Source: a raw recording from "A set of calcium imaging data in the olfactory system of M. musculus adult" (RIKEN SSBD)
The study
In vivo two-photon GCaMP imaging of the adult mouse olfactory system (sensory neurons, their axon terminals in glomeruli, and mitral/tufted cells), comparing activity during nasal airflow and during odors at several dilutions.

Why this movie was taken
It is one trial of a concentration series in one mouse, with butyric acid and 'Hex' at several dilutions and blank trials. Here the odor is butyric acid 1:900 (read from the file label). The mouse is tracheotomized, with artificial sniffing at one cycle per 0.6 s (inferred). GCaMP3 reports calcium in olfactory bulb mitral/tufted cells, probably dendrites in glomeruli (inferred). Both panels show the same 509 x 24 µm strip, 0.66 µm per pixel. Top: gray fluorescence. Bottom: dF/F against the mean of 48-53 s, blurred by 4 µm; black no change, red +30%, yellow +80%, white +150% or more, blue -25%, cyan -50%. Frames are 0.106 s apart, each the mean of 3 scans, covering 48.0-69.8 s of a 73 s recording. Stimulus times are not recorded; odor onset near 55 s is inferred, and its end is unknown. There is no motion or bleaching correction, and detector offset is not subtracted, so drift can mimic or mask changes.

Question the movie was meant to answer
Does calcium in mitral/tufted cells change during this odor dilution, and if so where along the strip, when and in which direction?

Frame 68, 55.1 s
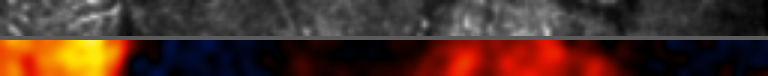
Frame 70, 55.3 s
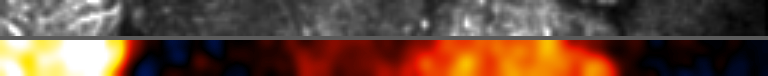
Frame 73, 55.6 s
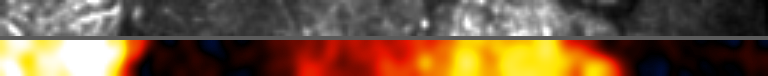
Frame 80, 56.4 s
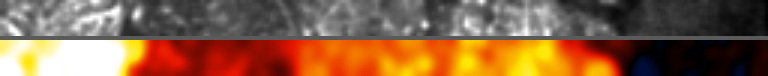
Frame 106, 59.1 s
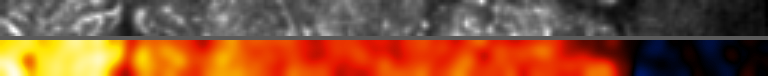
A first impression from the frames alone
Fast, early excitation that fades within sniffs, and is larger at weaker odor. Frames: it rises to about 80% by 55.5 s, then its crests shrink from about 84% (56.1 s) to 54% (57.9 s), 39% (59.1 s) and 26% by about 61 s, while the fibrous end holds 130% crests. Notes on other trials: the same glomerulus is nearly silent at 1:100 and reaches almost 140% at 1:8100. Inference: output falls as concentration rises, and in this trial the balance seems to tip against it during the stimulus. Inhibition that grows with concentration, presynaptic inhibition, receptor antagonism or depolarization block of sensory axons could each do this.

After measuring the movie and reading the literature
Stronger butyric acid quiets one sensitive glomerulus
In one mouse, one odor-processing unit of the olfactory bulb answered weak butyric acid strongly, a medium dose less and a strong dose hardly at all, in single trials whose order is unknown.

What could not be tested comes first: no sensory terminals, no blockers, no repeats, no known trial order, no sniff clock. Response and timing are seen; the cause is inferred.

Sensory neurons sharing one receptor converge on one glomerulus, where mitral and tufted cells read them. Stronger odor should give stronger output. The bright glomerulus here, A, does the reverse for butyric acid, in 3 of 3 dilutions, one trial each, one mouse. Early responses are +133% at 1:8100, +73% at 1:900 and +2% at 1:100. In the same trials neighbor B grows with dose and the left glomerulus is constant, so neither delivery nor imaging plane explains it.

The fade is also real. At 1:900 crests fall from +87% to +27% by 60.9 s. Two corrections: it takes many sniffs, and it is nearly as deep at 1:8100, so this trial is no tipping point. It depends on odor: Hex brings A to a similar peak and leaves 69% after 5 s, against 34% and 25% for butyric acid at 1:8100 and 1:900.

The best explanation, about 50%, is overdrive: sensory neurons depolarize until spikes fail, and recover as odor clears. A 2024 paper shows smaller peaks, rapid adaptation and strength-dependent rebound in the most sensitive glomerulus and attributes them to spike failure in the nose (PMC11633753). The main rival, about 30%, is inhibition between glomeruli (PMC11908152). B is not required, but glomeruli outside the strip could act. Against overdrive: A keeps a blank-like rhythm at 1:100, and its fitted fade is slower at 1:900 than at 1:8100.

I also measured sniff phase. A moves opposite to neighbor C during butyric acid in 3 of 3 trials, and in phase during Hex. It flips at onset in 2 of 3 and swings back after odor in 2 of 3. This holds without C as reference, and sideways motion is far too small to cause it. But the blank shows the same antiphase at a similar fraction of brightness, and the left glomerulus flips too, after odor, in 3 of 3. So strong odor may only uncover an ordinary airflow rhythm.

Could processing produce this? Each frame averages 3 scans, giving under 6 frames per sniff: this blunts the rhythm but cannot reverse the dose order. The color scale stops at 150% and clips the strongest responses, but gray values give the same order. The left glomerulus's constancy may be indicator saturation. The excerpt ends at 69.8 s, so later recovery at 1:100 is unseen. Axial motion is untested.

The label suggests these trials are plotted in Figure 6 or S6 of a paper I could not open. Dose reversal and fade are a new case of a known kind; the phase change was not found in the passages read.

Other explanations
1. Lateral or feedforward inhibition, including presynaptic inhibition, growing with dose: about 30%. For: more glomeruli active at higher dose; the left glomerulus is strongly driven by butyric acid but not Hex, which could explain odor-specific fade; this is the model in PMC11908152. Against: A fades at 1:8100 while B is silent, and the left glomerulus has the same size at all three doses. Inhibition from outside the strip cannot be tested. In PMC11633753, GABA-B and D2 blockers were used to test presynaptic inhibition for another odor, and the authors concluded that the drop arises in the nose.
2. Receptor antagonism, inverse agonism or an inhibitory transduction path at high dose: about 8%. Fits dose order and washout, but butyric acid also activates A strongly, so it needs two opposing actions.
3. Carry-over or trial-order adaptation: about 9%. For: before odor A is in phase with C in the 1:100 and 1:900 trials (0 of 8 blocks antiphase) but antiphase in blank, 1:8100 and Hex (8 of 8), which suggests residual butyric acid in exactly the two trials with weaker responses. Against: fade occurs inside single trials, and 1:8100 fades without that sign.
4. Plane change, drift, saturation or F0 error: about 3%. Alignment, A/far ratio and gray amplitudes argue against.
The first reader's 'balance tips in this trial' is too narrow: similar proportional fading occurs at 1:8100.

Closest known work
PMC11633753 (opened), the nearest. Same: mouse mitral/tufted glomeruli by two-photon; the most sensitive glomerulus has sustained larger responses to weak odor and smaller, rapidly adapting ones to strong odor, with rebound whose delay depends on strength; attributed to spike failure in sensory neurons. Differs: ethyl tiglate and hexyl acetate, GCaMP6f, awake mice; no sniff-phase analysis in the passages returned. Left as new here: butyric acid, a tracheotomized mouse with fixed artificial sniffs, and the sniff phase across dose and washout.
PMC11908152 (opened in passages). Same: increase-then-decrease dose responses in nearly half of mitral/tufted glomeruli, commoner in sensitive ones. Differs: explained by inhibition between glomeruli, and the decrease is not rapid adaptation; awake.
PMC8059884 (opened in passages). Same: adapting and suppressive dynamics changing with odor and concentration, mirrored in glutamate input. Differs: no dose reversal of phase in the passages read.
PMC12236928 (opened in passages): early activation then lateral inhibition within a sniff; a rival mechanism.
PMC7198493 (opened in passages): depolarization silencing of sensory neurons, also by mechanical stimuli, in neurons lacking OMP.
PMC8474650 (opened in passages): bulb output can adapt while input is steady; a rival.
PMC7335155 (search abstract only): antagonism in sensory neurons.

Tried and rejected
Recruitment of B as the cause of the fade: rejected as necessary, because A fades at 1:8100 with B silent. F0 inflation as the cause of the dose order: rejected, A/far 1.49-1.73 before odor against 5.27, 3.86, 1.61 early in odor. Whole-strip focus loss or bleaching: rejected, neighbors hold or grow. Intrinsic fatigue of A's output cells: unlikely, Hex at the same peak is sustained. Complete silence of A at 1:100: rejected, a 1.67 Hz rhythm of 0.06 remains, off-peak 0.009 or less. Phase change as a product of reference C: rejected, it appears on a fixed within-trial clock. Phase change as sideways motion: rejected, predicted 0.2% or less against 3-15%. Phase flip as proof of overdrive, or as special to A: dropped after a check (blank has the same phase and relative size; the left glomerulus flips too). Registration during 1:100 odor failed and was not used.

